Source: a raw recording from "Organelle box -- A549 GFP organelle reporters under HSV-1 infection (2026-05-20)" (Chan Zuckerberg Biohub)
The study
Live A549 human lung adenocarcinoma cells, each well carrying one GFP-tagged organelle marker, were left uninfected or given mCherry-tagged herpes simplex virus 1 (HSV-1) at MOI 3 and imaged on a spinning-disk confocal every 3 h. With this marker, 16 infected fields (well B4) and 9 uninfected fields (well A4) were filmed.

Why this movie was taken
It is one field of infected well B4, part of a collection pairing organelle reporters with virus, nuclear and label-free channels. It was not chosen for what it shows. Top left: GFP-VPS35 (retromer / endosomes), maximum projection that may not span the cells' whole depth. Top right: label-free phase, reconstructed from brightfield, one plane. Bottom left: the virus's mCherry, which fills infected cells, one plane. Bottom right: Hoechst (DNA), one plane. Eight frames, at 0, 3, 6, 9, 12, 15, 18 and 21 h after virus was added; 0.349 µm per pixel. Contrast is fixed, gamma 0.7; the brightest parts can saturate. Bleaching, drift and focus are uncorrected. Cells can move, divide or detach unseen between frames. Fields of one well may overlap and are not independent replicates.

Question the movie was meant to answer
Do the VPS35 signal, viral mCherry, nuclei and cell shape change over 21 h after virus is added, and if so when and in which cells?

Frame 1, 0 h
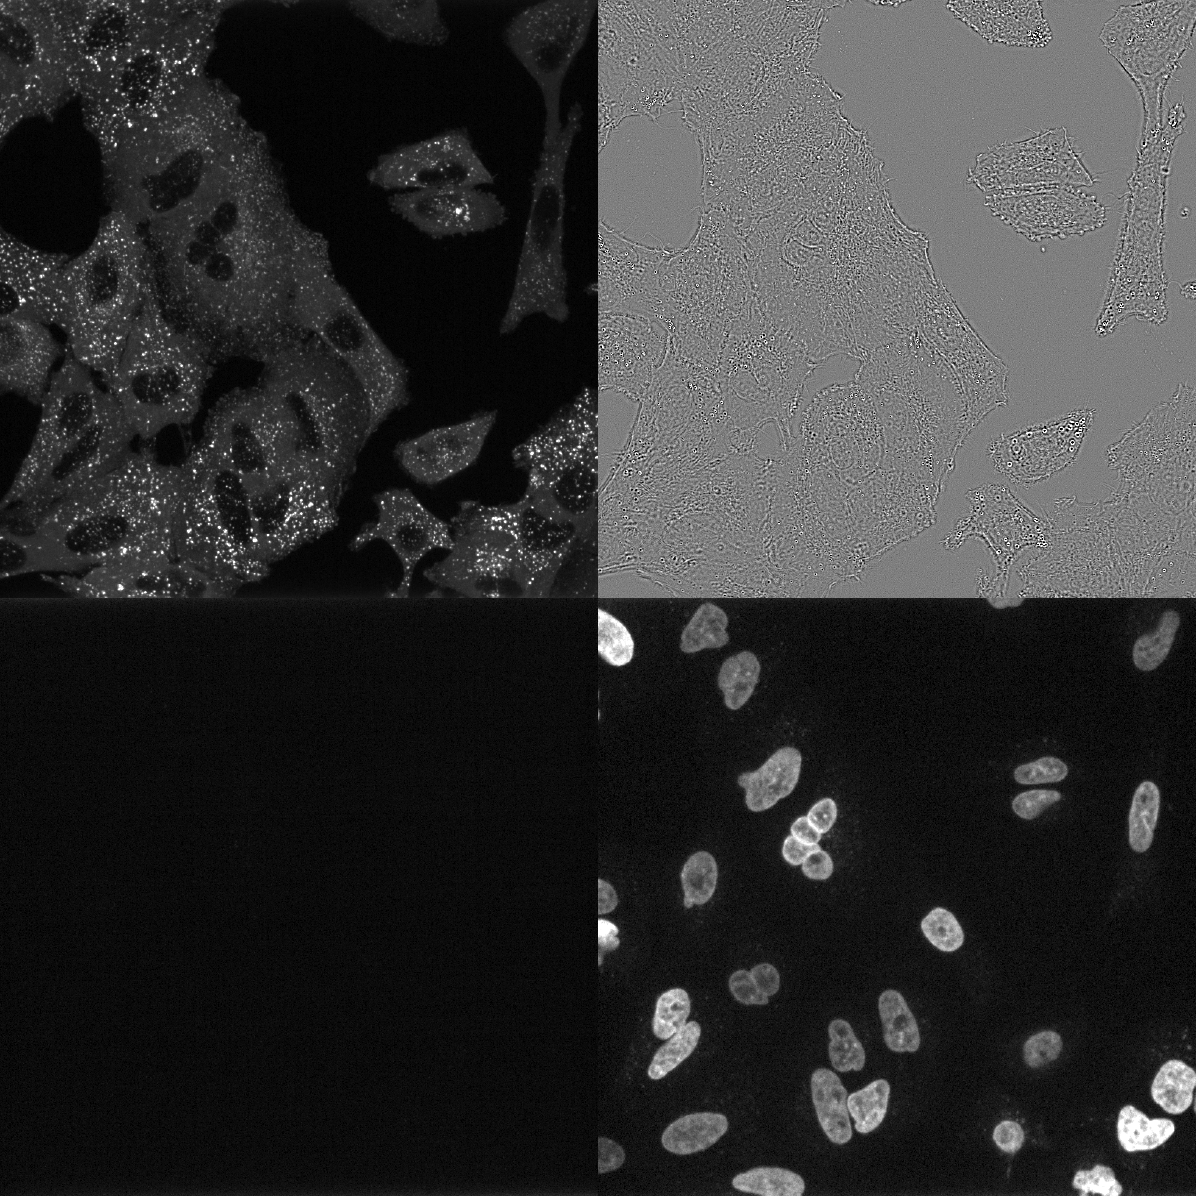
A549 lung epithelial cells sort membrane proteins through endosomes, and VPS35 is the core of retromer, the coat that retrieves receptors from endosomes to the Golgi or plasma membrane. VPS35 cycles between the cytosol and endosomal membrane, which explains why these cells show many bright puncta over a dim cytosolic haze, with the nuclei dark. Puncta load and brightness differ from cell to cell, probably reflecting reporter level and cell thickness.

HSV-1 is about to test this system. From other work, the virus delivers its DNA to the nucleus, expresses genes in a cascade, replicates in nuclear compartments that push host chromatin aside, and takes its final envelope from trans-Golgi or endosome-derived membranes, so retromer-bearing endosomes could be disturbed or recruited.

At 0 h the cells look uninfected. No mCherry rises above background, as expected before viral genes are expressed; this does not tell us which cells have taken up virus. Most cells are flat and spread in a cohesive sheet with open margins, alongside a few isolated cells. Most nuclei are smooth ovals with textured chromatin and dark, probably nucleolar, areas. One broad cell holds a cluster of four small nuclei or lobes, an abnormality that predates any plausible viral effect.

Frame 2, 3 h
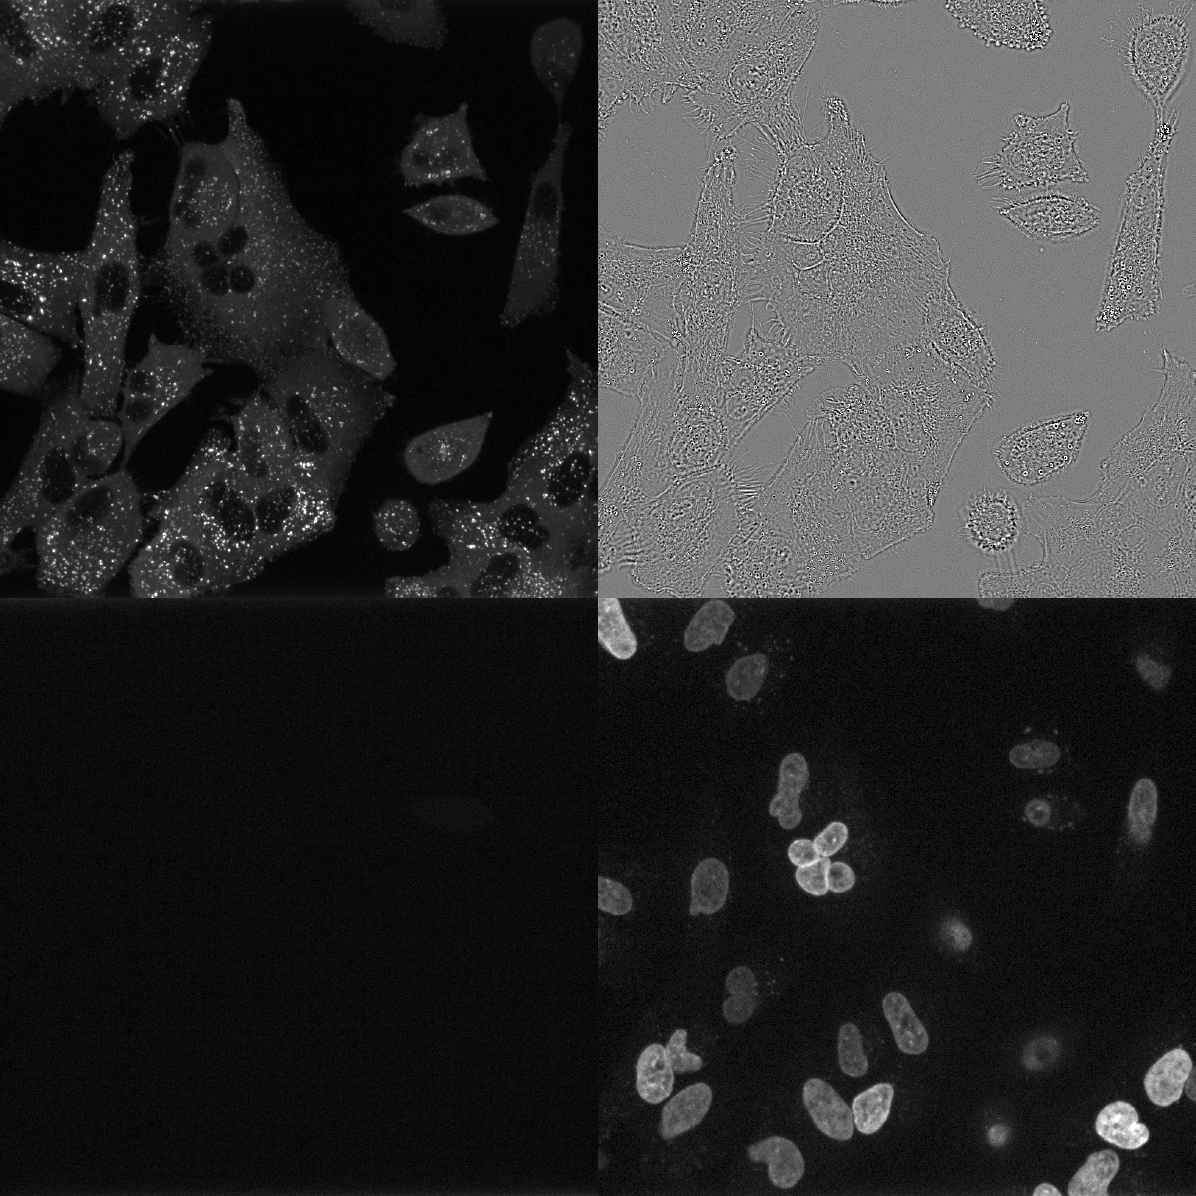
The cells are pulling in and losing contact with their neighbours. The sheet has opened gaps spanned by fine, taut strands, probably retraction fibres left where adhesions still hold. Several cells have drawn up into compact bodies, and one small isolated cell is now nearly round.

One cell shows the first sign of viral gene expression: the lower of the isolated pair has faint mCherry, has narrowed to a spindle, and its nucleus now appears as a small ring in the imaged plane. Most contracting cells have no detectable mCherry. Uninfected fields of this experiment instead keep spreading over the same 3 h, so contraction belongs to the infected well rather than to imaging or routine culture. Either early infection reshapes cells before the reporter accumulates, or something in the inoculum does; no mock-inoculum condition is identified that would separate these.

VPS35 remains punctate in most cells, so retromer has not broadly left endosomes. Faint Hoechst specks around nuclei, a few of them already there at 0 h, stand out more in the contracted cells; their identity is uncertain, perhaps dye in endolysosomes. The nucleus beside the four-lobed cluster has become constricted, probably as its cell contracted. Blurred nuclei in rounded cells may simply have left the focal plane.

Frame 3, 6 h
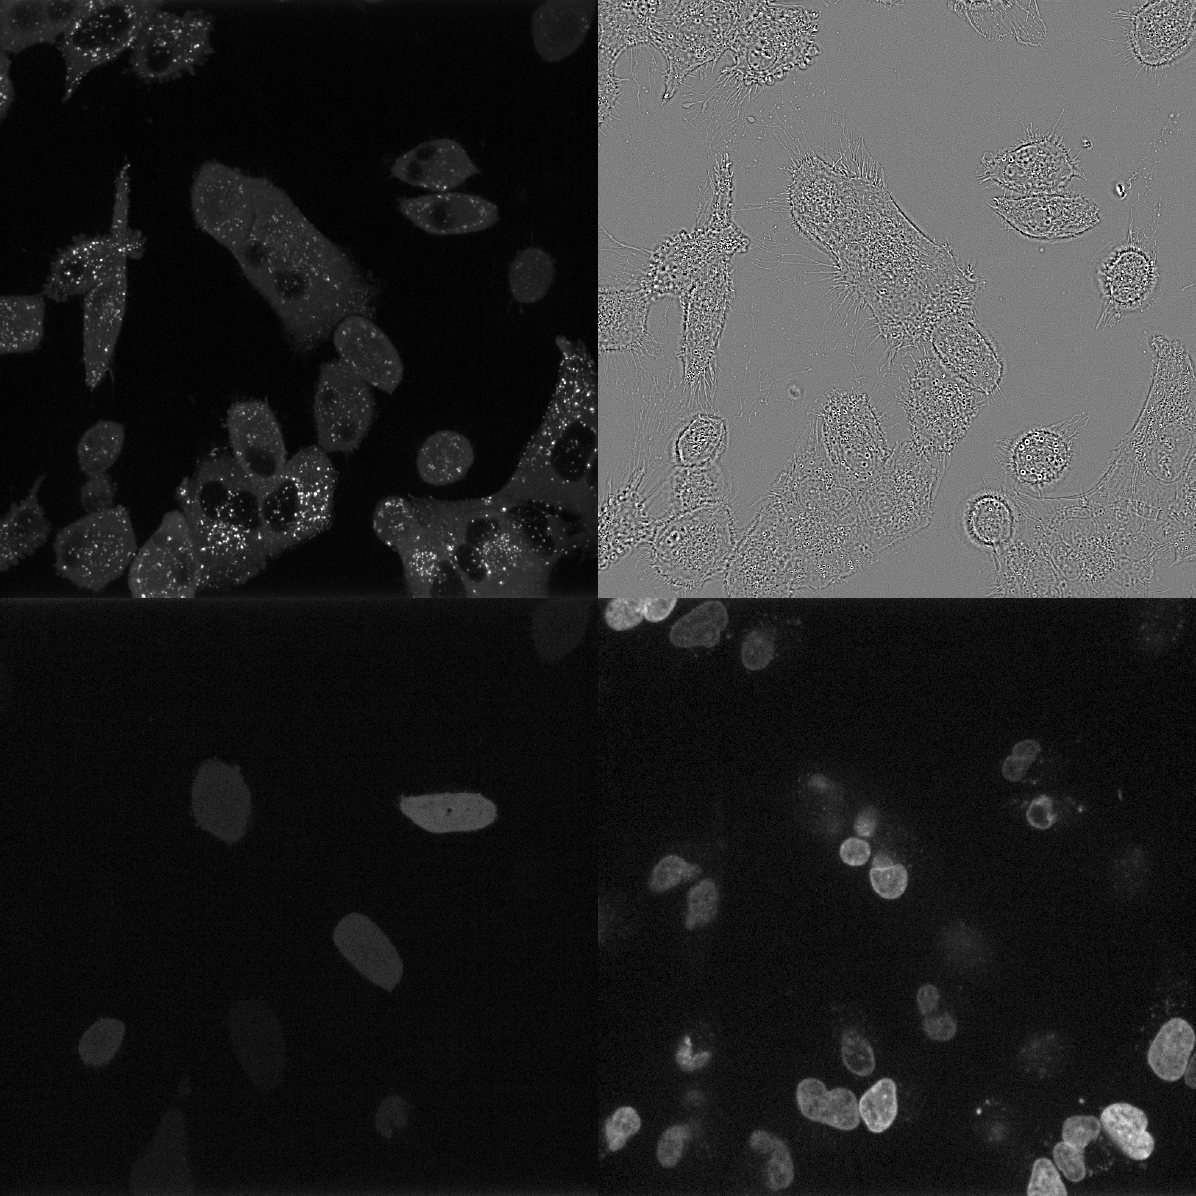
Viral gene expression is now spreading through the field, but out of step from cell to cell. The lower cell of the isolated pair, first positive at 3 h, has filled strongly with mCherry, while at least seven others have just become detectable, including the cell against the top of the broad multinucleate one. The pair's upper cell remains negative, so uptake or progression probably differs even between neighbours.

The sheet has broken into compact islands, leaving fine strands on the substrate; cells now cover about three fifths of their starting area, while uninfected fields have gained cover. Most positive cells are rounded or compact, but some negative cells are too, and the long cell at the margin has collapsed into a ball with no more than a trace of mCherry. Contraction can therefore precede clear reporter expression, cause still unresolved.

In the brightest cell, Hoechst outlines a clearer ring, fitting chromatin displaced by viral replication compartments, though a nucleolus or focal plane could contribute. Several positive cells have dim, sparse VPS35 puncta, while flat negative cells keep bright ones. Puncta have thinned relative to the cytosolic haze across the field, which uninfected fields do not show; but rounding stacks more cytosol into the projection, so retromer release is not established.

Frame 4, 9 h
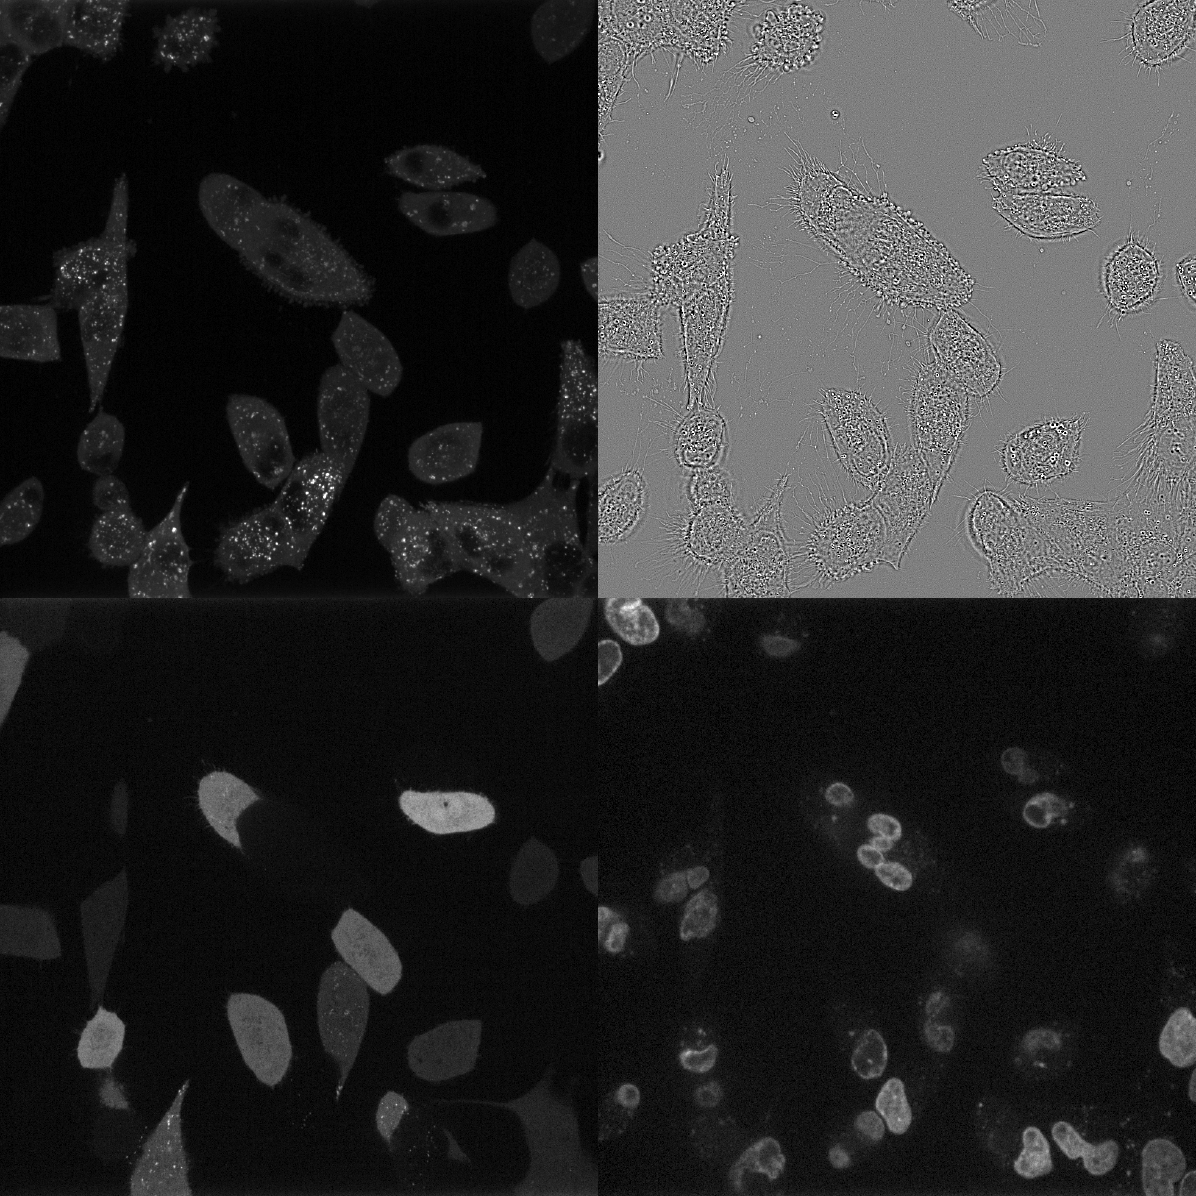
Infection has moved from scattered cells to most of the field. Well over a dozen cells now carry mCherry, and cells that were barely positive at 6 h have brightened strongly, as expected while viral genes stay active. The margin cell that balled up with no more than a trace of mCherry is now clearly positive and slightly re-spread, so in this cell contraction preceded strong reporter expression. The pair's upper cell shows a trace at most, which could be glow from its bright neighbour.

The multinucleate cell has also contracted, with mCherry only just above background, and its nuclei now have bright rims. Other nuclei look similarly hollow, including that of the brightest cell. This fits replication compartments pushing chromatin outward, although focus may add to it, and rims with so little mCherry argue for caution.

VPS35 puncta persist in infected cells. They have dimmed in the multinucleate cell, while the lower island, two abutting cells with almost no mCherry, keeps dense groups beside its nuclei. mCherry specks have appeared in the cell just above that island and also in cells with hardly any diffuse mCherry, including both islands along the lower margin. They could be endolysosomal or viral accumulations, or material taken up from infected neighbours.

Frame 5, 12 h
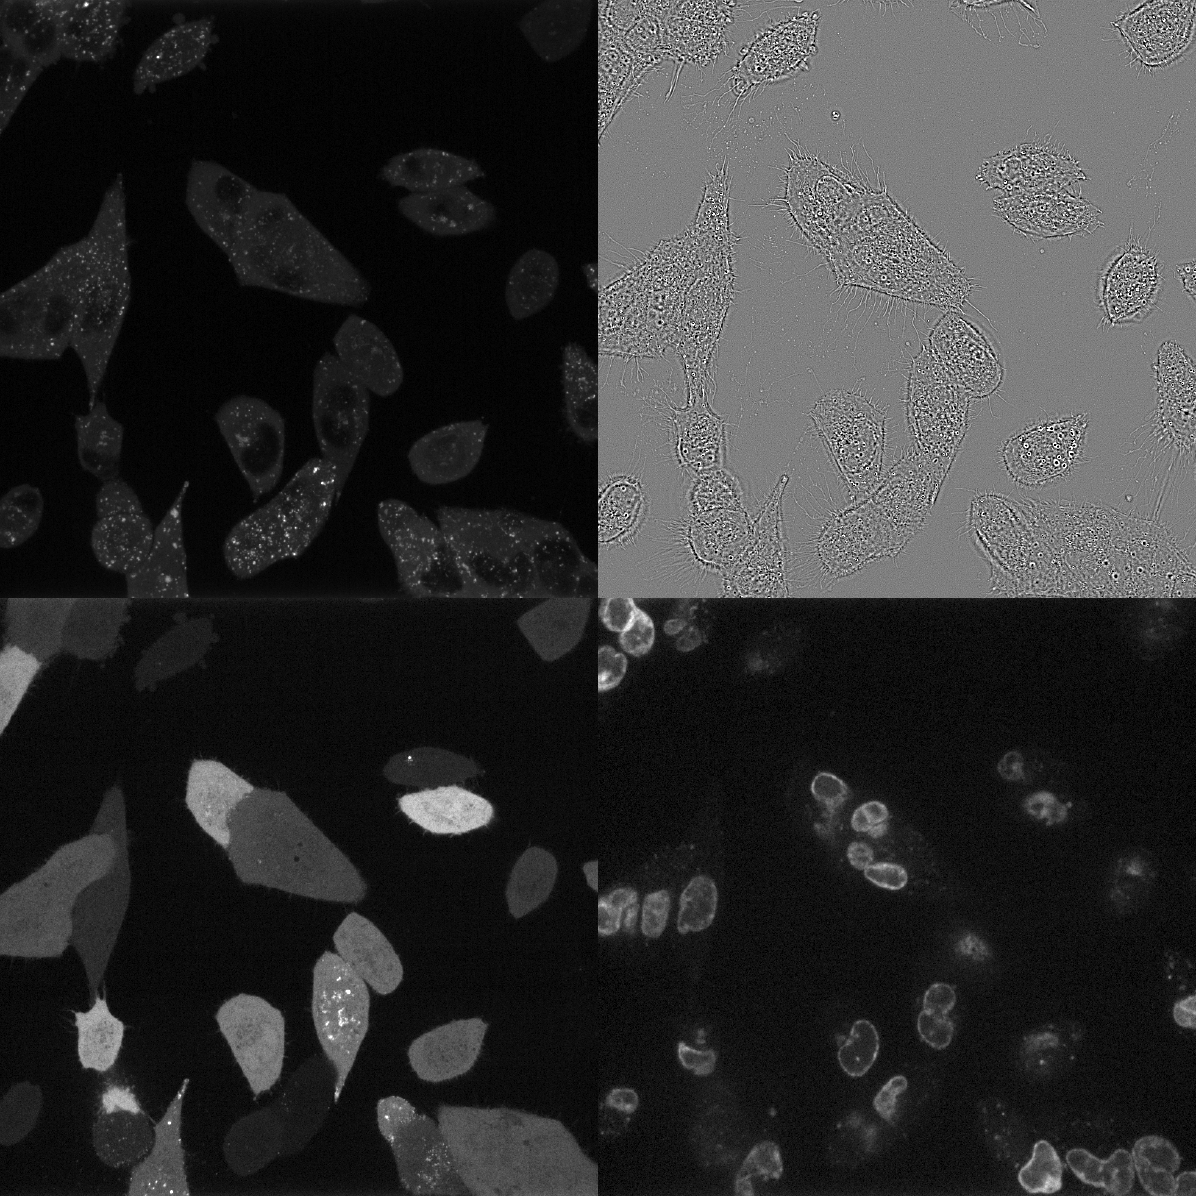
Infected cells are now probably fusing. At the lower right, the positive cell that at 9 h curved sharply around a reporter-negative one has given way to one large cell evenly filled with mCherry, holding both groups of nuclei with no border between them. Beside the left-hand spindle, the negative, blebbing cell and the positive cell at the margin have likewise become one even body, while the spindle stays distinctly dimmer behind a clear edge. Mixing cytoplasm would explain these sudden gains better than separate viral expression, and HSV-1 glycoproteins gB, gD, gH and gL can fuse cells (PMC10144430), though overlap and migration within 3 h cannot be excluded.

Infection has reached nearly every visible cell. The multinucleate cell has gone from almost no mCherry to an even, moderate fill, and the pair's upper cell is now clearly positive, 6–9 h after its neighbour. Such latecomers could be slow first-round infections or cells infected by progeny.

Contraction has stopped: total cell cover is unchanged, and blebbed margins have smoothed. Early rounding was therefore not simply a step toward death.

Several nuclei, including that of the multinucleate cell's bright neighbour, are thin Hoechst shells around dim interiors, strengthening the case for replication compartments displacing chromatin.

VPS35 puncta are sparse and dim in many strongly positive cells but bright in the weakly positive lower island, where the dense groups have dispersed. In one cell just above, mCherry specks have grown into large clumps, of unknown identity.

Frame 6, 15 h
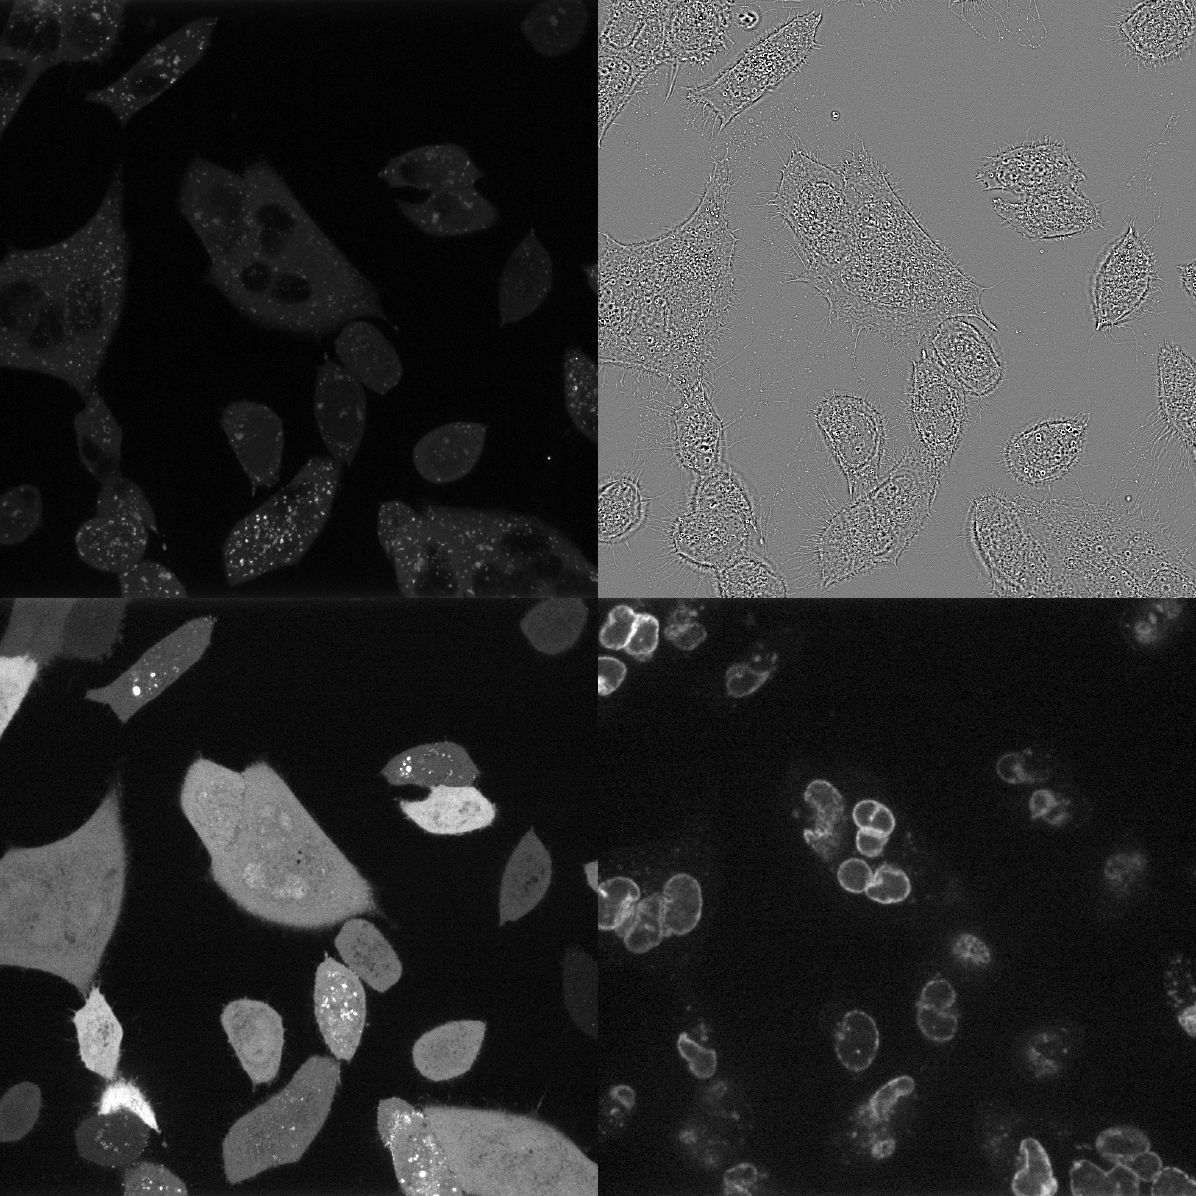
Infected cells probably go on fusing. The left-hand spindle and the large body beside it, about twofold apart in mCherry at 12 h, are now even, their border has disappeared, and their nuclei have drawn together. In the lower island, two cells still slightly unequal at 12 h have also become one evenly filled body. HSV-1 glycoproteins are known to drive such fusion, though without finer timing overlap cannot be excluded.

Contact alone is not enough. The multinucleate cell has brightened nearly threefold to match its upper neighbour, but that neighbour has not lost the mCherry that mixing should cost it, and a seam remains, so rising expression explains their likeness better. The isolated pair stays sharply unequal.

The multinucleate cell has spread. mCherry is enriched over some of its nuclei, which are hollow and enlarged, fitting the swelling that accompanies growth of HSV-1 replication compartments (PMC6832731). The neighbour's smooth nuclear shell has become elongated and ragged.

Fresh mCherry clumps fill the pair's upper cell and the elongated cell near the upper margin, so this accumulation is spreading among cells. VPS35 puncta are faint in the multinucleate cell, fine and scattered in the left-hand fused body, and bright in the lower island, which is now moderately positive: mCherry alone does not predict their loss.

